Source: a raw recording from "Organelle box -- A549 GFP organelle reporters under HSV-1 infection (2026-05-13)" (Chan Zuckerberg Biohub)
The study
Live A549 human lung adenocarcinoma cells, each well carrying one GFP-tagged organelle marker, are left uninfected or infected with mCherry-tagged herpes simplex virus 1 and imaged every 3 h. The collection allows organelles to be compared with and without virus.

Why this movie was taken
It is one of 16 fields from infected well B2 (MOI 3) with this marker; 9 fields from well A2 are uninfected controls. It was not chosen for what it shows. Four panels show one field: top left, GFP-GOLGA2 (Golgi marker), maximum projection that may not span the whole cell depth; top right, label-free phase reconstructed from brightfield, one plane; bottom left, viral mCherry, which fills infected cells, one plane; bottom right, Hoechst (DNA), one plane. Spinning-disk confocal, 0.352 µm per pixel. There are 8 frames, at 0, 3, 6, 9, 12, 15, 18 and 21 h after virus addition. Cells can move, divide or detach unseen between frames. Fluorescence is shown with fixed contrast and gamma 0.7; the brightest parts can saturate. Bleaching, drift and focus are uncorrected. Fields of one well may overlap and are not independent replicates.

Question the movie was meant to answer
Do the Golgi marker, viral mCherry signal, nuclei and cell shape change over 21 h after virus addition, and if so when and in which cells?

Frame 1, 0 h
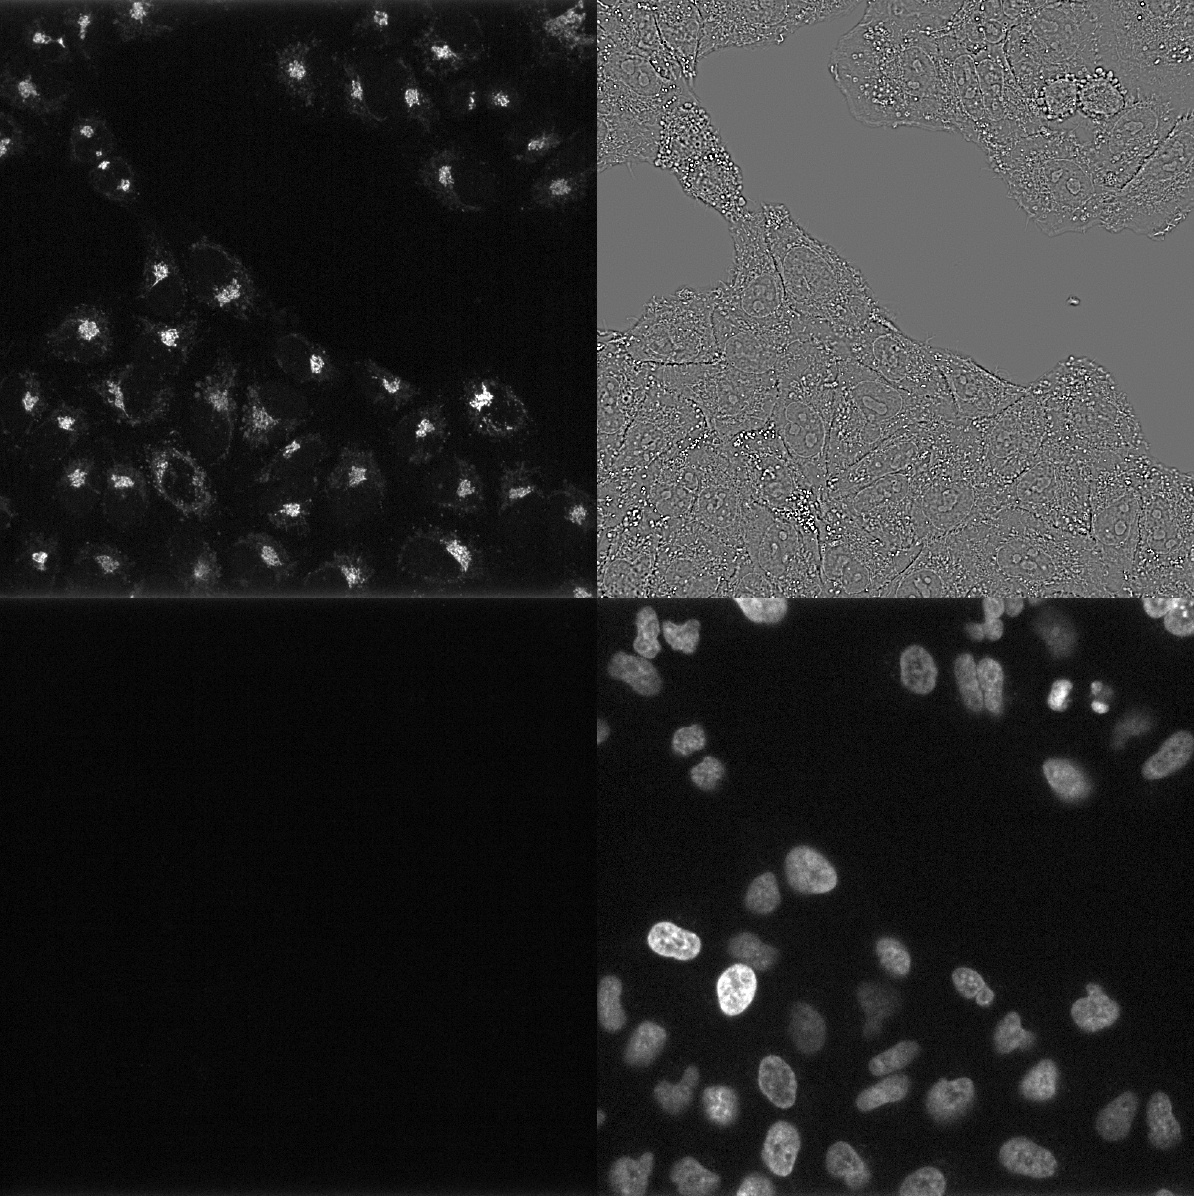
These A549 lung epithelial cells are at their pre-expression baseline, with a Golgi organised as in an uninfected cell. GOLGA2 (GM130) is a cis-Golgi matrix protein that helps tether incoming vesicles and link stacks into a ribbon. In interphase cells, dynein and microtubules normally gather that ribbon near the centrosome, and here most cells hold one compact GOLGA2 cluster beside the nucleus. A few differ already: one cell in the lower sheet spreads its marker in a ring around the nucleus, and one at the sheet's free edge has spots scattered beyond its main cluster. Uninfected wells contain such cells too, so dispersed Golgi alone will not diagnose infection.

The cells form flat, cohesive sheets with smooth free edges around bare substrate, and phase contrast shows nucleoli in many nuclei. Hoechst shows mostly oval or lobed interphase nuclei, with variable brightness. Two rounded, granular neighbours in the upper island have condensed DNA, split into pieces in one; a pair finishing division is the likelier reading, though dying cells can look similar in a single frame.

HSV-1 replicates in the nucleus, and its new particles use Golgi and endosomal membranes for envelopment and exit. No cell shows viral mCherry, as expected before viral genes are expressed, so this frame cannot tell which cells have taken up virus. The experiment asks whether the ribbon, nuclei and adhesion change once mCherry appears.

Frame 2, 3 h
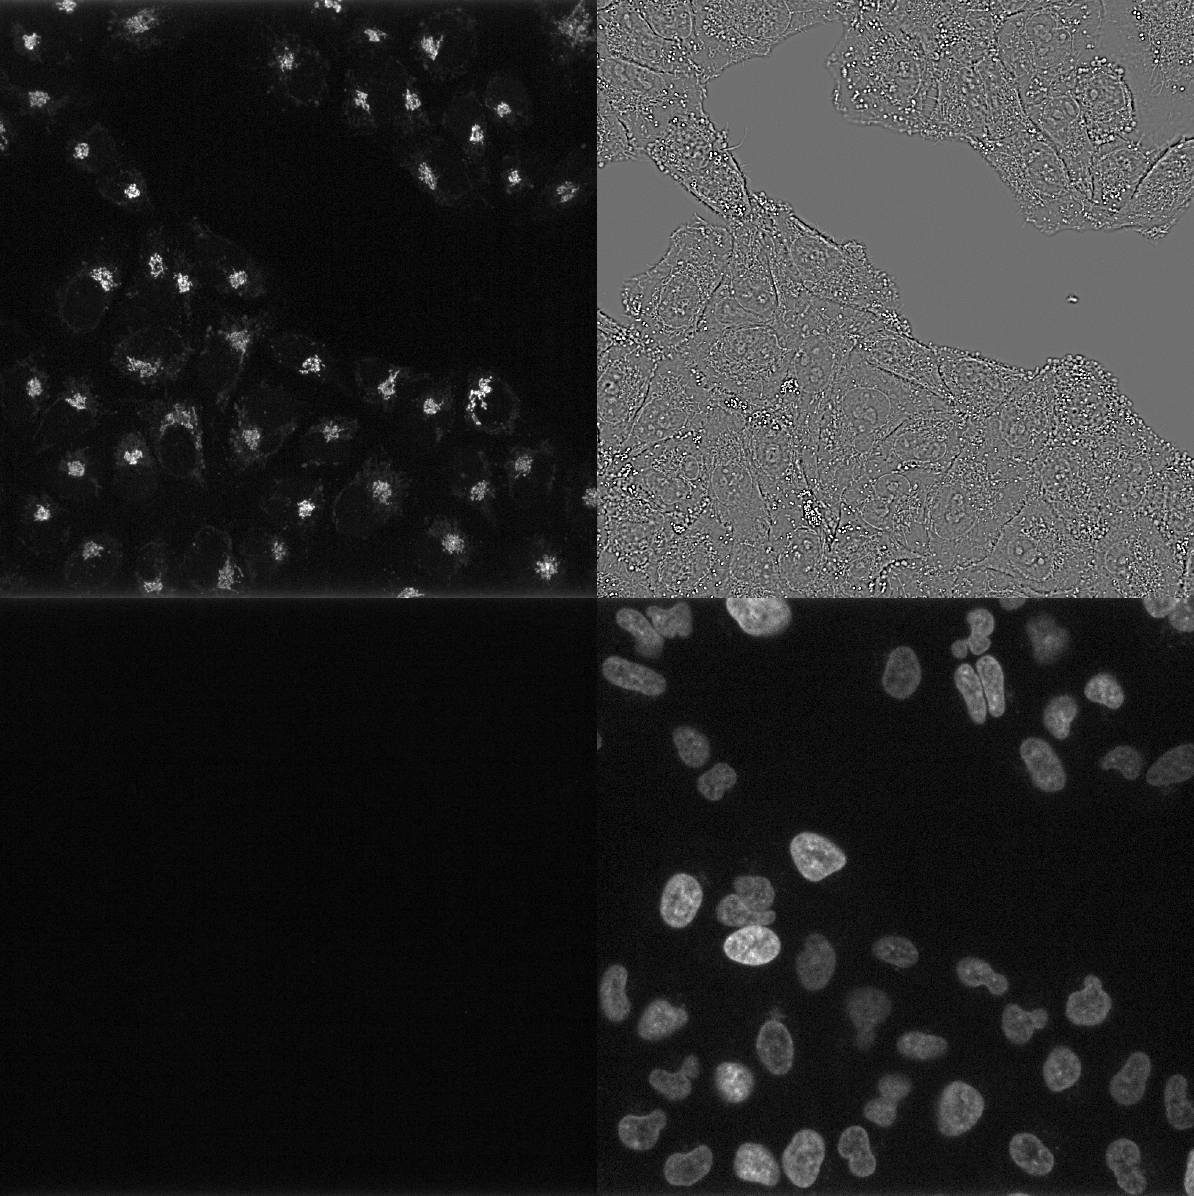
The cells still behave like an uninfected, motile epithelium, and the clearest change looks like recovery from division. The two rounded cells in the upper island are replaced, almost in place, by two cells with decondensed interphase nuclei and one compact GOLGA2 cluster each. They were probably newly divided daughters, though the division itself was not seen. One has flattened; the other keeps surface blebs, so its re-spreading is incomplete. In dividing cells generally, the Golgi disperses and then reassembles as chromatin decondenses. The granular pair in the narrow bridge may be doing the same, since its scattered GOLGA2 spots have become one cluster per cell.

Elsewhere the ribbons stay juxtanuclear, and the ring-like Golgi in the lower sheet now gathers more to one side of its nucleus. Cells at the free edges shift and spread while keeping their neighbours.

No cell shows mCherry. Virus may already have entered and begun early transcription, but any reporter protein is still below detection.

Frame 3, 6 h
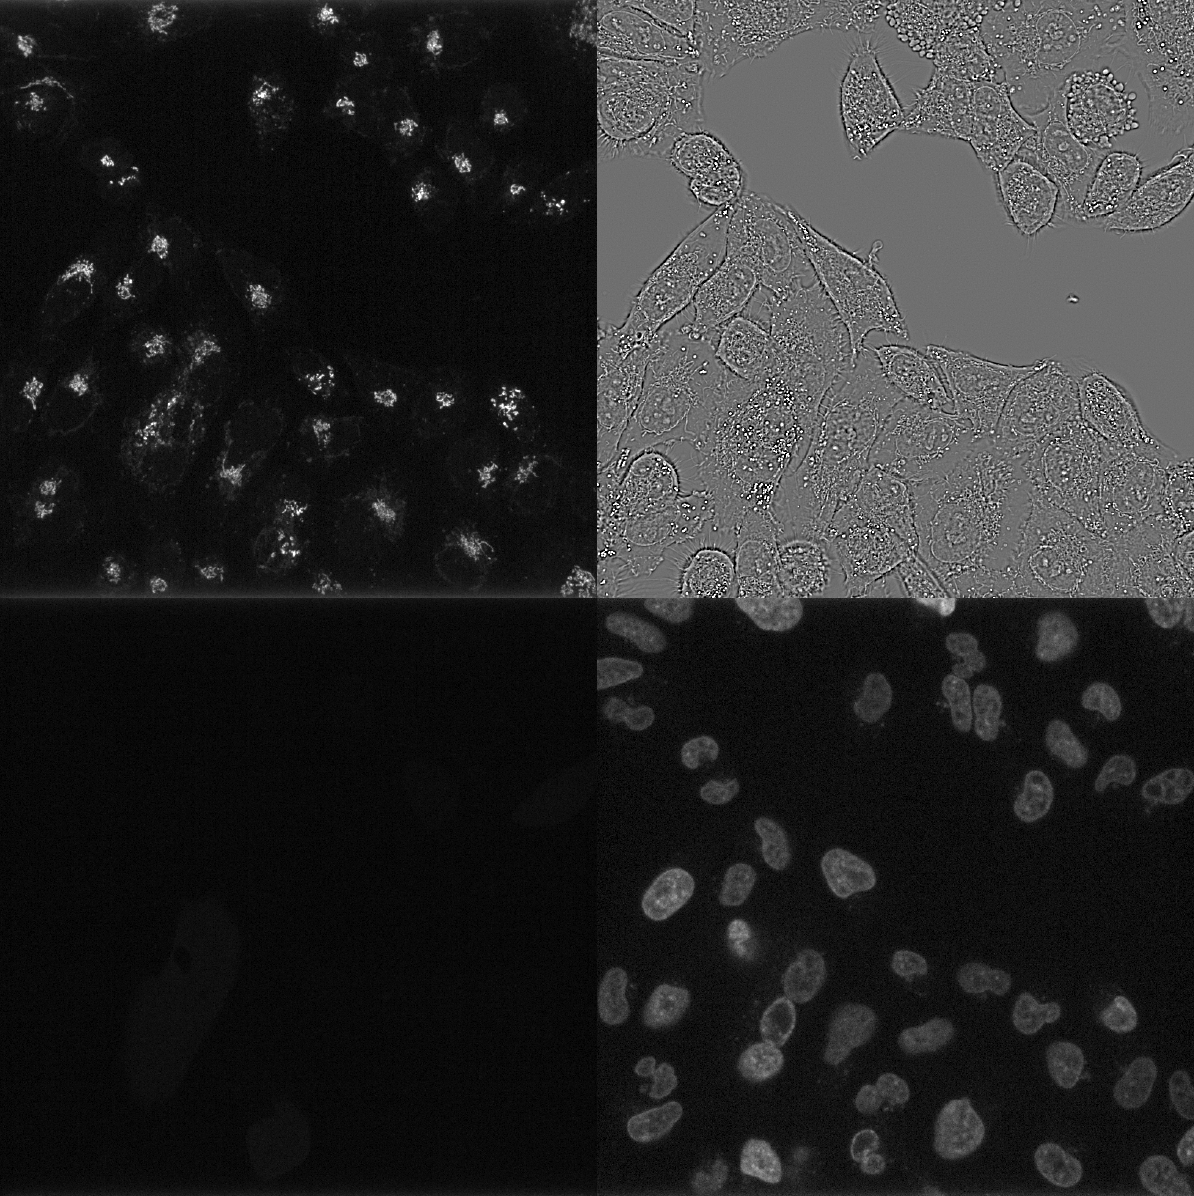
The infection becomes visible as the first cells accumulate mCherry, still very faintly, and their nuclei and Golgi change with it. The strongest is a large granular area in the lower sheet spanning about three nuclei, either overlapping cells or possibly an early fusion. Its GOLGA2 is scattered in fragments, and one nucleus has a dark interior with Hoechst pushed to the rim. A cell near the bottom and one at the free edge of the upper island combine faint mCherry, dispersed GOLGA2 and hollowed chromatin. This fits viral replication compartments displacing host chromatin, though no viral DNA is labelled. Another faintly positive neighbour has a rimmed nucleus but compact Golgi, so nuclear change may come first.

Cell shape changes more widely: many cells contract, gaps open and retraction fibres remain. The daughter that still blebbed at 3 h, and a cell above it, are covered in blebs. Most contracting cells show no detectable mCherry, yet uninfected wells stay flat and keep spreading at this time. The contraction is therefore probably an effect of virus exposure that precedes the reporter rather than of handling, although a difference between wells cannot be excluded. At the lower sheet's edge, an mCherry-negative cell has a looser GOLGA2 cluster and a partly cleared nucleus, so it may already be infected.

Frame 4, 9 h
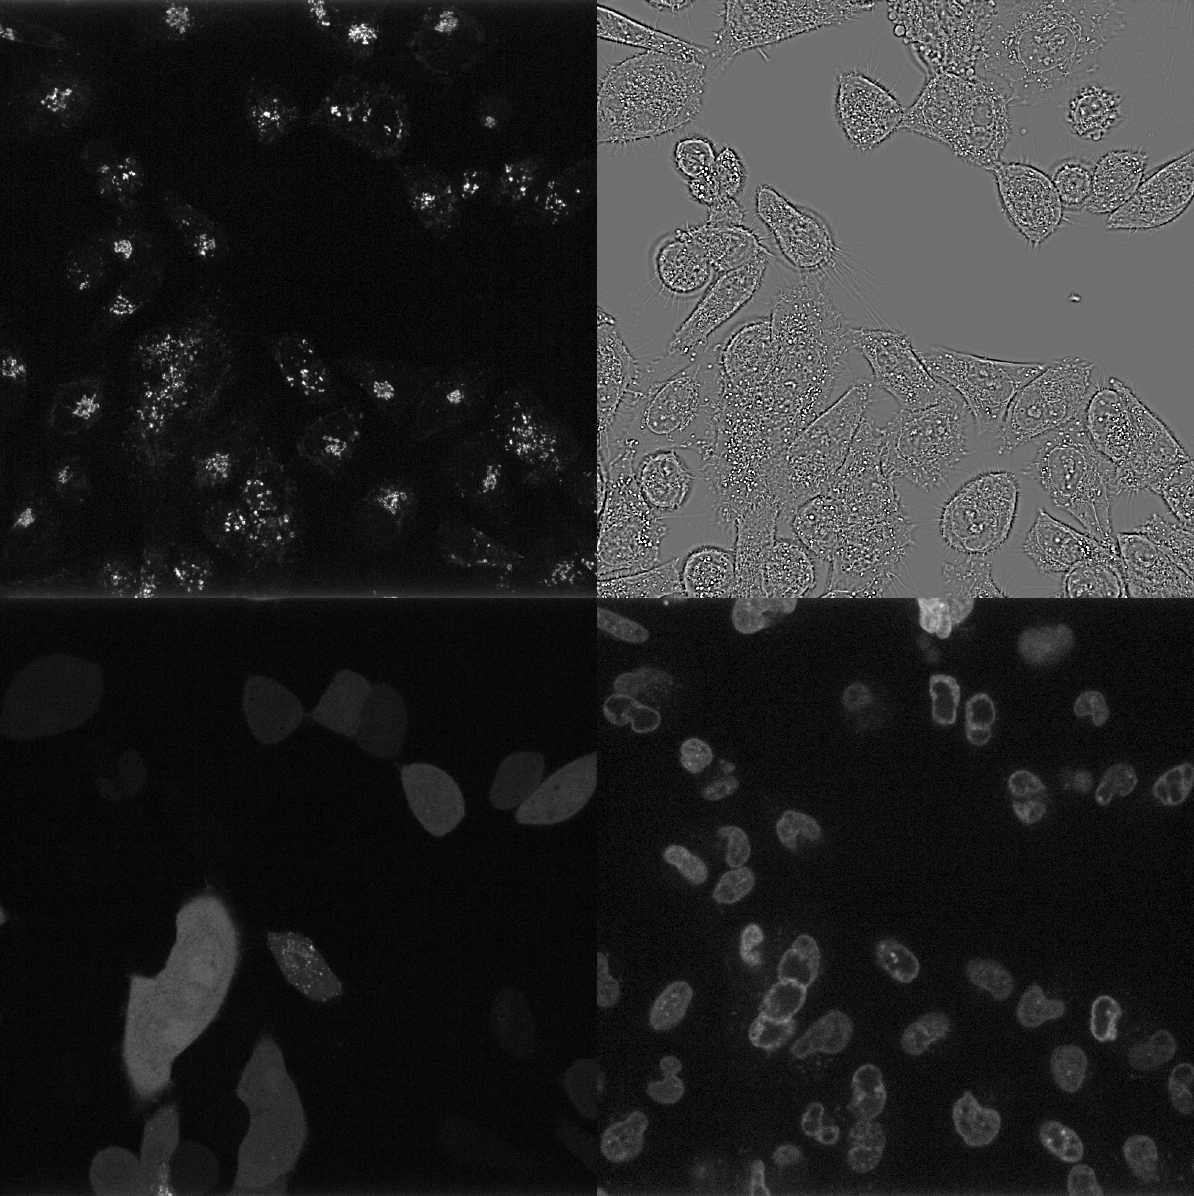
Infection has moved into strong viral gene expression in part of the field, with mCherry detectable over roughly 40% of nuclei, and it now tracks with remodelling of nuclei and Golgi. The large lower-sheet area has the most mCherry, evenly shared around a row of hollow, rim-stained nuclei, with GOLGA2 fragments throughout. This makes fusion more likely than overlap; a second positive area, near the bottom, encloses two nuclei and may be another syncytium. HSV-1 glycoproteins can drive such fusion.

The upper-island cells differ in mCherry level, so most probably remain separate. They contract into a chain held by thin bridges, with chromatin pushed outward and GOLGA2 in loose spots. The edge cell that was negative at 6 h now has faint mCherry and a fully rimmed nucleus, suggesting that both its Golgi loosening and its nuclear change began before detectable reporter.

Two spread mCherry-negative neighbours keep compact ribbons and ordinary nuclei. Other negative cells round up, and the blebbing daughter cell shrinks but keeps an intact nucleus and one GOLGA2 spot. One edge cell carries punctate mCherry with scattered GOLGA2, and its chromatin is drawn to the rim around a few bright foci; the puncta could be vesicular or aggregated reporter.

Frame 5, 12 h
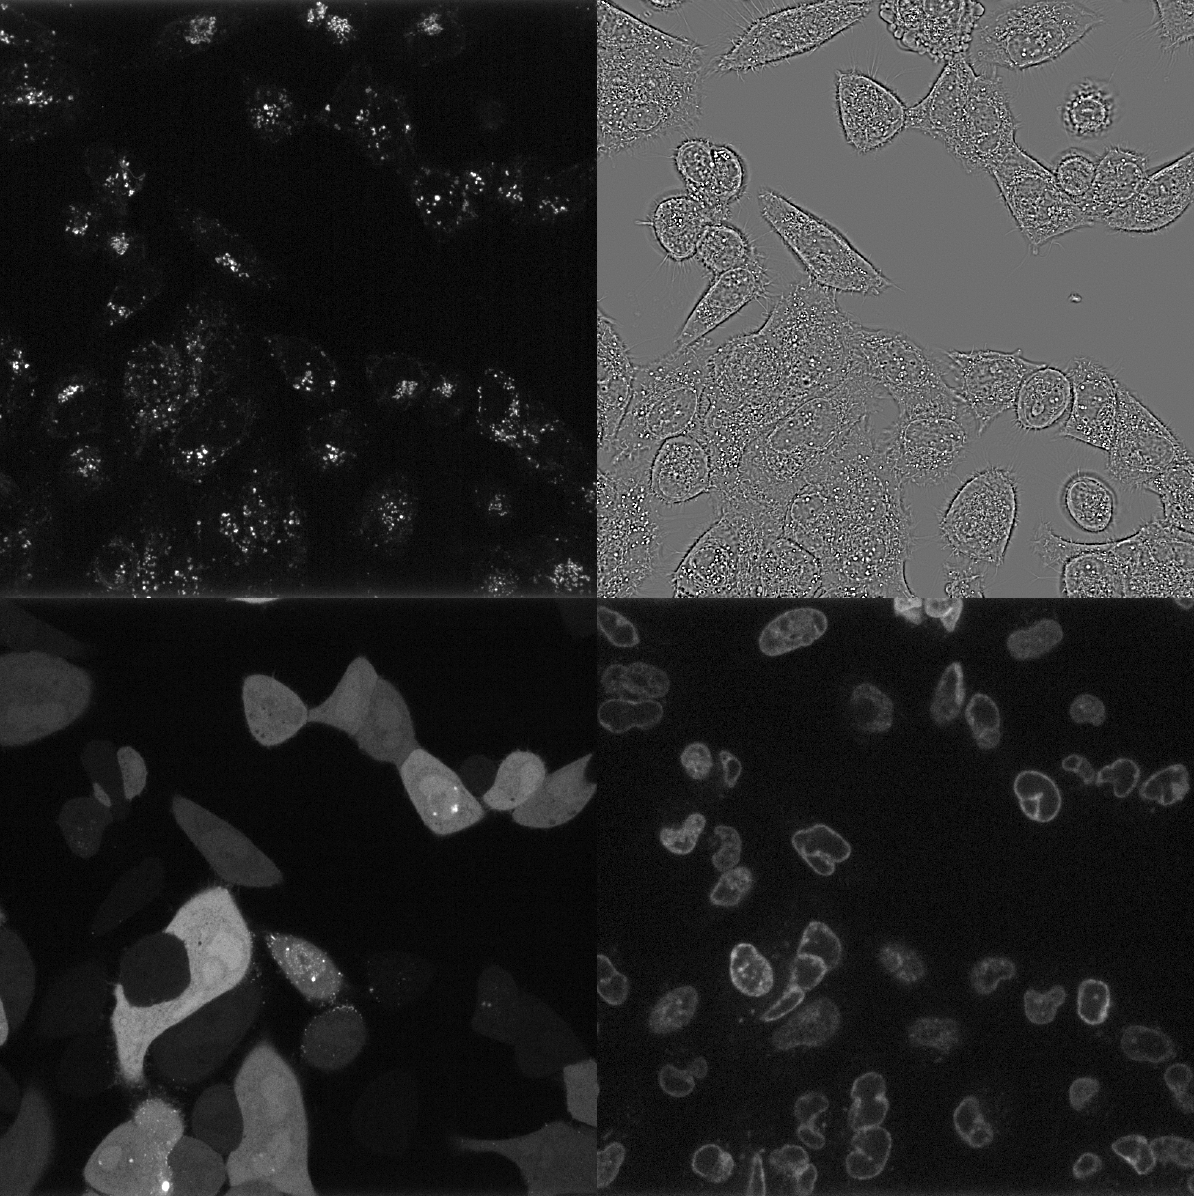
Viral expression now spreads to cells that lagged while intensifying in the early ones. The spindle-shaped cell above the lower sheet, at or near background at 9 h, gains mCherry and its chromatin moves to an enlarged nuclear rim, yet its beaded GOLGA2 stays gathered beside the nucleus. That supports nuclear remodelling preceding full Golgi dispersal in this cell. The right-hand edge cell instead loosened its Golgi and cleared its nucleus within the same interval, so the order there was not resolved.

The probable syncytium brightens, and its GOLGA2 fragments become finer and dimmer, suggesting further Golgi breakdown or loss of marker. Two much dimmer neighbours press sharply into it, so their cytoplasm has not mixed and fusion remains selective. Upper-chain cells also keep distinct mCherry levels.

Contraction reverses in several infected cells, which flatten and restore broad contacts, so the earlier rounding was not simply terminal. mCherry puncta grow brighter in some cells and dot the edge of one beside the punctate cell; these may be reporter aggregates, vesicles or released virus.

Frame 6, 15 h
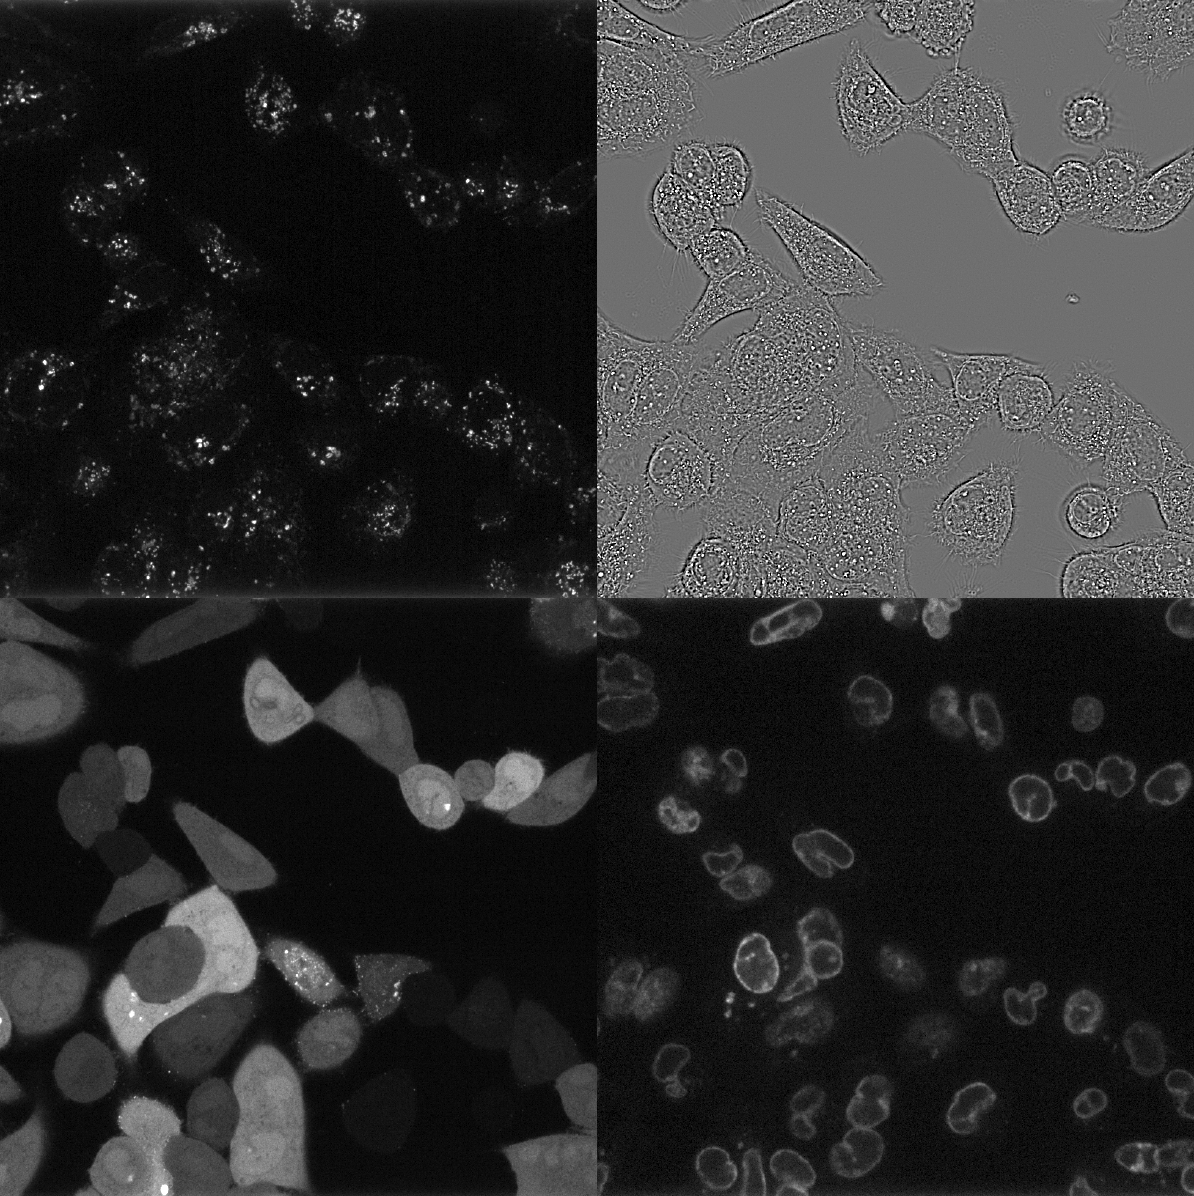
Infection is nearly field-wide, because late cells now express virus while early ones stay strongly positive. The spindle cell above the lower sheet brightens further, and its GOLGA2 cluster now loosens into spots around its rimmed nucleus. In this cell the main Golgi dispersal follows the outward movement of chromatin. Elsewhere mCherry is a late indicator: an isolated lower cell remains barely positive despite a sharper chromatin rim and scattered GOLGA2.

Fusion may be spreading. At the lower sheet's left edge, two cells that differed in mCherry are replaced by one evenly labelled area around two close nuclei. Two dim cells in the small left cluster also match in level, but a notch remains in their outline and puncta stay in one, so similar expression is the safer reading. The round cell enclosed by the large syncytium brightens but keeps a sharp border, so its signal probably reflects its own infection.

In the upper chain, one spread cell rounds up again while its neighbours stay attached. mCherry puncta now also appear in the punctate cell's neighbour, which gains diffuse signal, and at one end of the large syncytium. There several lie on DNA-bright specks outside the nuclei, so engulfed debris may contribute; the other puncta remain unresolved.

